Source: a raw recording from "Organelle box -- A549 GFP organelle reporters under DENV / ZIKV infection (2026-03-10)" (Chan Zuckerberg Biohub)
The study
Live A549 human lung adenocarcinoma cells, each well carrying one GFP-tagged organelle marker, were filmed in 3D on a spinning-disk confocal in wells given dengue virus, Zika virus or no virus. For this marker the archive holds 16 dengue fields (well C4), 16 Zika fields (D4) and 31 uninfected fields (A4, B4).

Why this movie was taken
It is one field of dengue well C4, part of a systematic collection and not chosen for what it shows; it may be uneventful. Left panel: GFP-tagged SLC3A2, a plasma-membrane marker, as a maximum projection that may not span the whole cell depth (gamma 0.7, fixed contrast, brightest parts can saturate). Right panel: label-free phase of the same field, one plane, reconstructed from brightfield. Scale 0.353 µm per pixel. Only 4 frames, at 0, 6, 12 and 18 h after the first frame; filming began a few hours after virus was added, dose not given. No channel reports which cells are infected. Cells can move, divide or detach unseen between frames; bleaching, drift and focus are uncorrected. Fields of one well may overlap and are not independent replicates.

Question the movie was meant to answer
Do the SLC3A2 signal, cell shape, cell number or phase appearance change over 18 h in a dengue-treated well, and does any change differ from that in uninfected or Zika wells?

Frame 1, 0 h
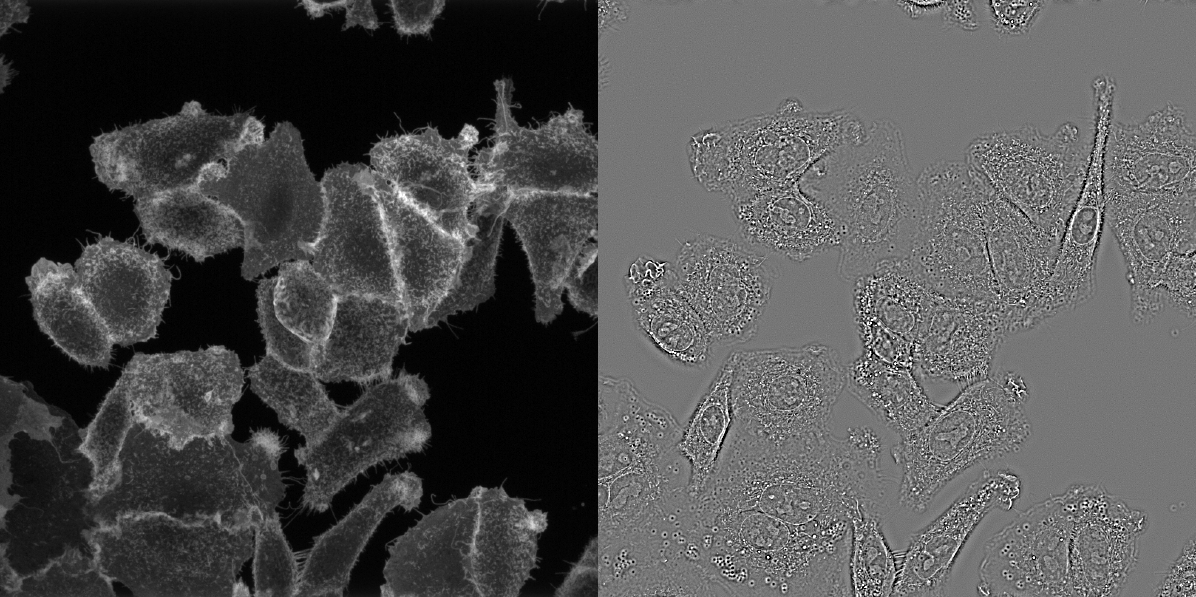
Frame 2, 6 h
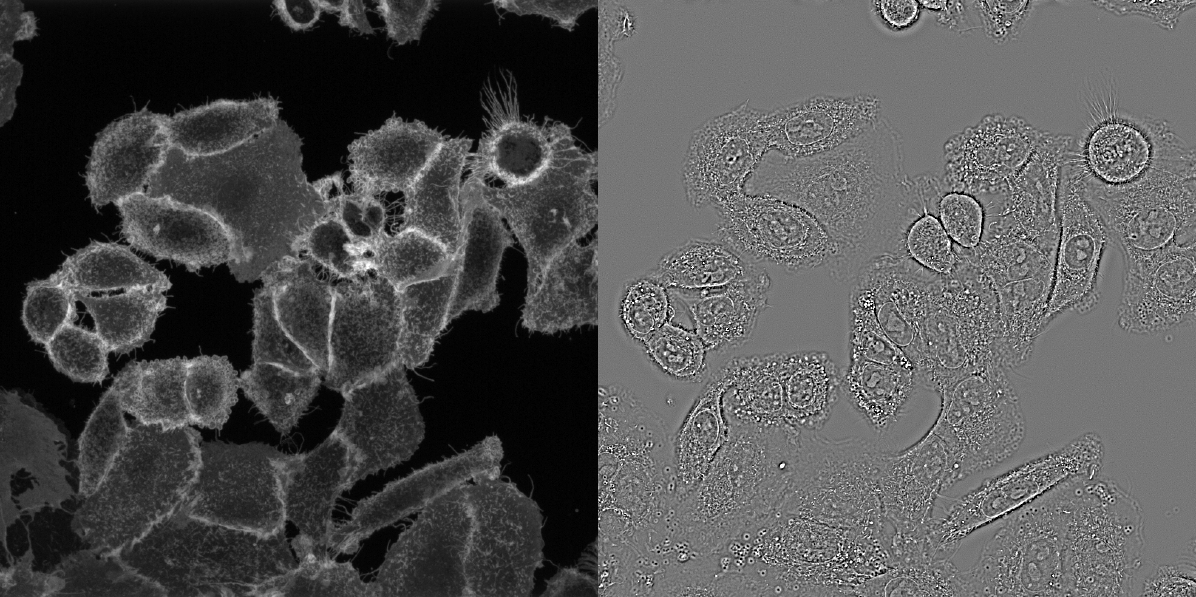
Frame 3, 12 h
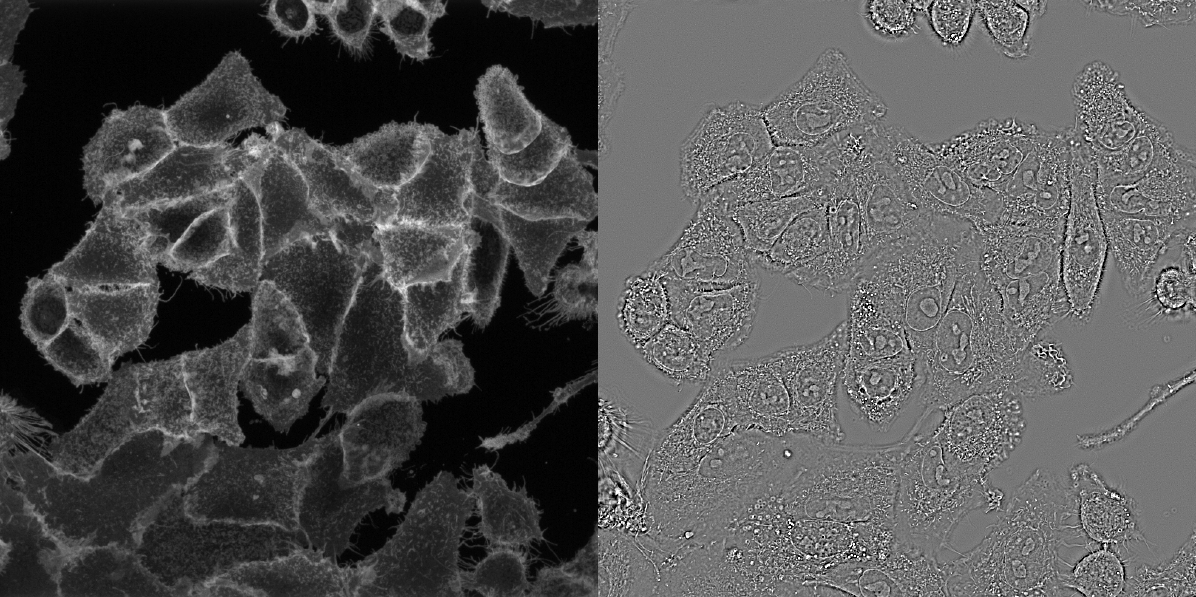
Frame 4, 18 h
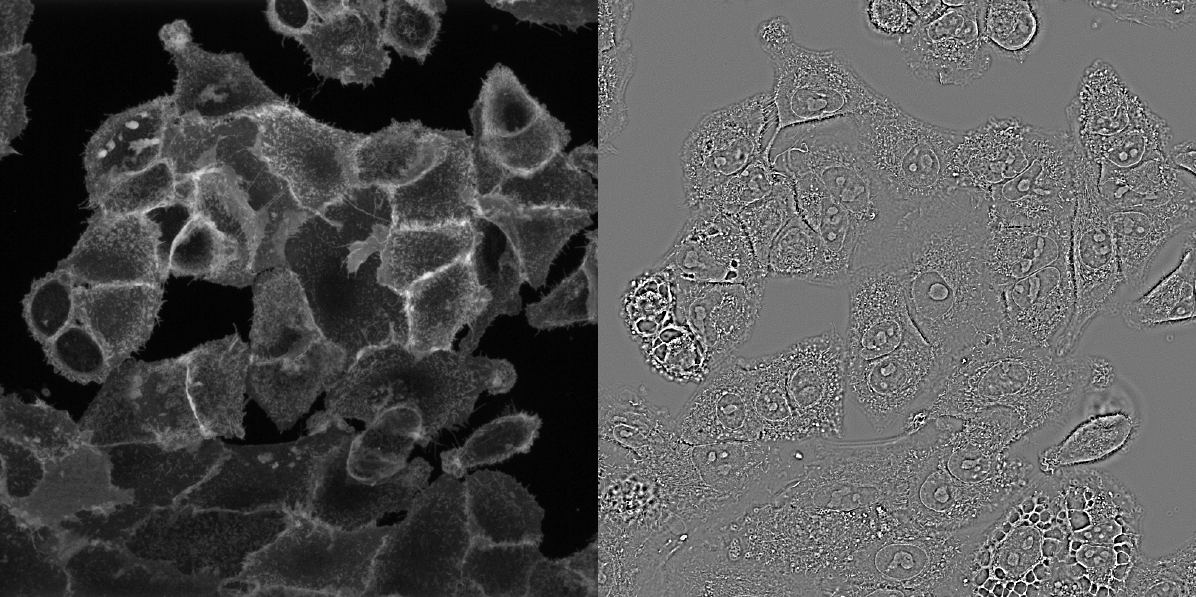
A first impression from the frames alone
Extreme foam-like vacuolation appears within six hours at two separate sites. Seen: at 18 h these cells are packed with large round compartments, while adjacent cells keep ordinary granular cytoplasm. The lower-right cells show no such foam at 12 h. The two sites are far apart in the field, and the foam affects both flat cells (lower right) and compact, probably tall cells (left), so spreading state alone does not explain it. Known: flavivirus remodelling of the ER, endolysosomal swelling and macropinosome accumulation can all make vacuoles. Inference: a threshold-like switch in a few cells, from infection or from stress. Which organelle is swollen is unknown.

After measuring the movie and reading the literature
Foamy vacuoles fill some dengue-well cells late
In one well given dengue virus, five cells of one field filled with large, watery-looking bubbles between two frames six hours apart while most neighbours stayed normal; similar foam was seen at the last time point in the two other fields of that well and in neither of two uninfected fields, but whether the foamy cells are infected, and what is swollen, was not tested.

What could not be tested comes first. Nothing in this material marks infected cells or internal organelles, and dengue is one well. Cause and compartment are therefore inferred.

What is seen is firm. By 18 h five cells of this field are packed with round or polygonal compartments around intact nuclei: three at lower right and a compact pair at left. Most other cells keep granular cytoplasm. Three of the five show no foam at 12 h; the other two were rounded then and could have hidden it. At lower right 38 segmented compartments have a median diameter of 4.4 µm, with lumens darker than empty field and bright walls, as expected of watery vacuoles and not of lipid droplets. Foam appears in one phase plane, so projection or averaging cannot have made it. The 6 h sampling does make its onset look abrupt, and this field was picked for its foam.

By eye each of the other two dengue fields has one clear foamy cell at 18 h; neither uninfected field has any. The Zika field has at least two partly vacuolated cells, so dengue specificity is not supported. Measurement backs only the main movie: clustered compartments 0, 0, 0, 29. At 18 h DENV_8 and DENV_10 score 5 and 6, no better than Zika's 4, and Zika scores 4 at 0 h. A looser setting shows no rise in either dengue field. Dengue fields also had higher phase contrast from the start and more cell cover. With 2 of 2 unselected dengue fields against 0 of 2 uninfected, chance alone is 1 in 6.

The walls exceed the lumens by 2.1 GFP levels, against about 40 at a junction; this is small but above the shifted null (0.81 SD). It mildly disfavours fresh plasma-membrane vacuoles, but a surface-dominated projection could hide inner rims.

The reading I keep is exposure-linked swelling of an internal compartment, with ER leading. The nearest work opened is a review of ER-derived vacuolation in Zika-infected cells, with a myoblast study; dengue vacuolates blood monocytes. Macropinocytic swelling, possible in A549, and well stress stay open. What is left as new is only the live view in A549 of a dengue-treated well. I do not keep the 'threshold-like switch', nor a sister-cell link, which rests on two guessed pairs.

Blind scoring of all 63 fields with contrast normalised, then viral antigen and an ER marker, would decide.

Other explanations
1. Well-specific stress (handling, inoculum additives, density) without infection: about 0.2. For: one well; dengue fields already differ at 0 h in phase contrast. Against: most cells look normal and one pair is bridge-linked at 18 h in DENV_10. Not excluded.
2. Macropinosome or endolysosome swelling, infection-linked or not: about 0.4 as the compartment (overlaps other causes). For: A549 form macropinocytic vacuoles under Jaspine B; wall GFP is slightly above null. Against: wall contrast is about 5% of a junction's; but the marker may be sorted away or hidden by projection.
3. Spontaneous vacuolation in this line: about 0.15. For: small vesicles in uninfected cells; few control fields. Against: no foam in eight uninfected frames.
4. Lipid droplets: about 0.03. Lumens are darker than empty field, nucleoli bright; phase is high-pass, so not absolute.
5. Focus or reconstruction artefact: about 0.02. The phase panel is one plane, not a projection; neighbours in that plane are sharp and normal, and compartments tile around nuclei. Reconstruction may sharpen the walls but not create foam in selected cells.

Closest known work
Nearest opened: PMC6971992 (review, passages): ER-derived vacuoles in Zika-infected cells by time-lapse and electron microscopy, leading to paraptosis-like death. Same: large vacuoles in flavivirus-exposed cells. Differs: Zika, infection and ER origin shown. The primary paper it cites, PMC5470047 (Monel 2017), could not be opened.
PMC7508361 (passages opened): paraptosis-like vacuolation in Zika-infected human myoblasts. Differs in virus and cells.
PMC8121593 (passages opened): dengue added to whole blood; vacuolated cells 82.5% against 24.1% mock at 24 h, linked to TNF-alpha. Same virus; monocytes, not A549.
PMC9640912 (passages only; abstract seen): live single-cell ER reporter in dengue infection, ER expansion. My word search returned no vacuole passage; figures not seen.
PMC2045667 (not opened, search text): dengue triggers the unfolded protein response in A549.
PMC9267113 (passages opened): macropinocytic vacuoles in A549 under Jaspine B. Same cells, no virus.
Left as new: only the live label-free sight of such foam in A549 of a dengue-treated well, with onset bracketed to 6 h.

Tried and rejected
First detector missed the obvious foam: discarded. Second detector validates on DENV_2 only; its loose setting fires on cell edges, gaps and granules, and its strict setting misses foam visible in DENV_8 and DENV_10. Thresholds were not normalised for the higher phase contrast of dengue fields. Rejected or unsupported: lipid droplets; 'threshold-like switch' (6 h gaps, one partly vacuolated neighbour); dengue specificity (Zika field partly vacuolated); inherited state in sister cells. GFP fall at lower right (57.9, 53.3, 43.6, 37.7; field median 64 to 55) begins before foam and includes cell movement and bleaching, so it is not used. 'Spreading state does not explain it' is supported only by the presence of foam in both flat and compact cells, not by a test.

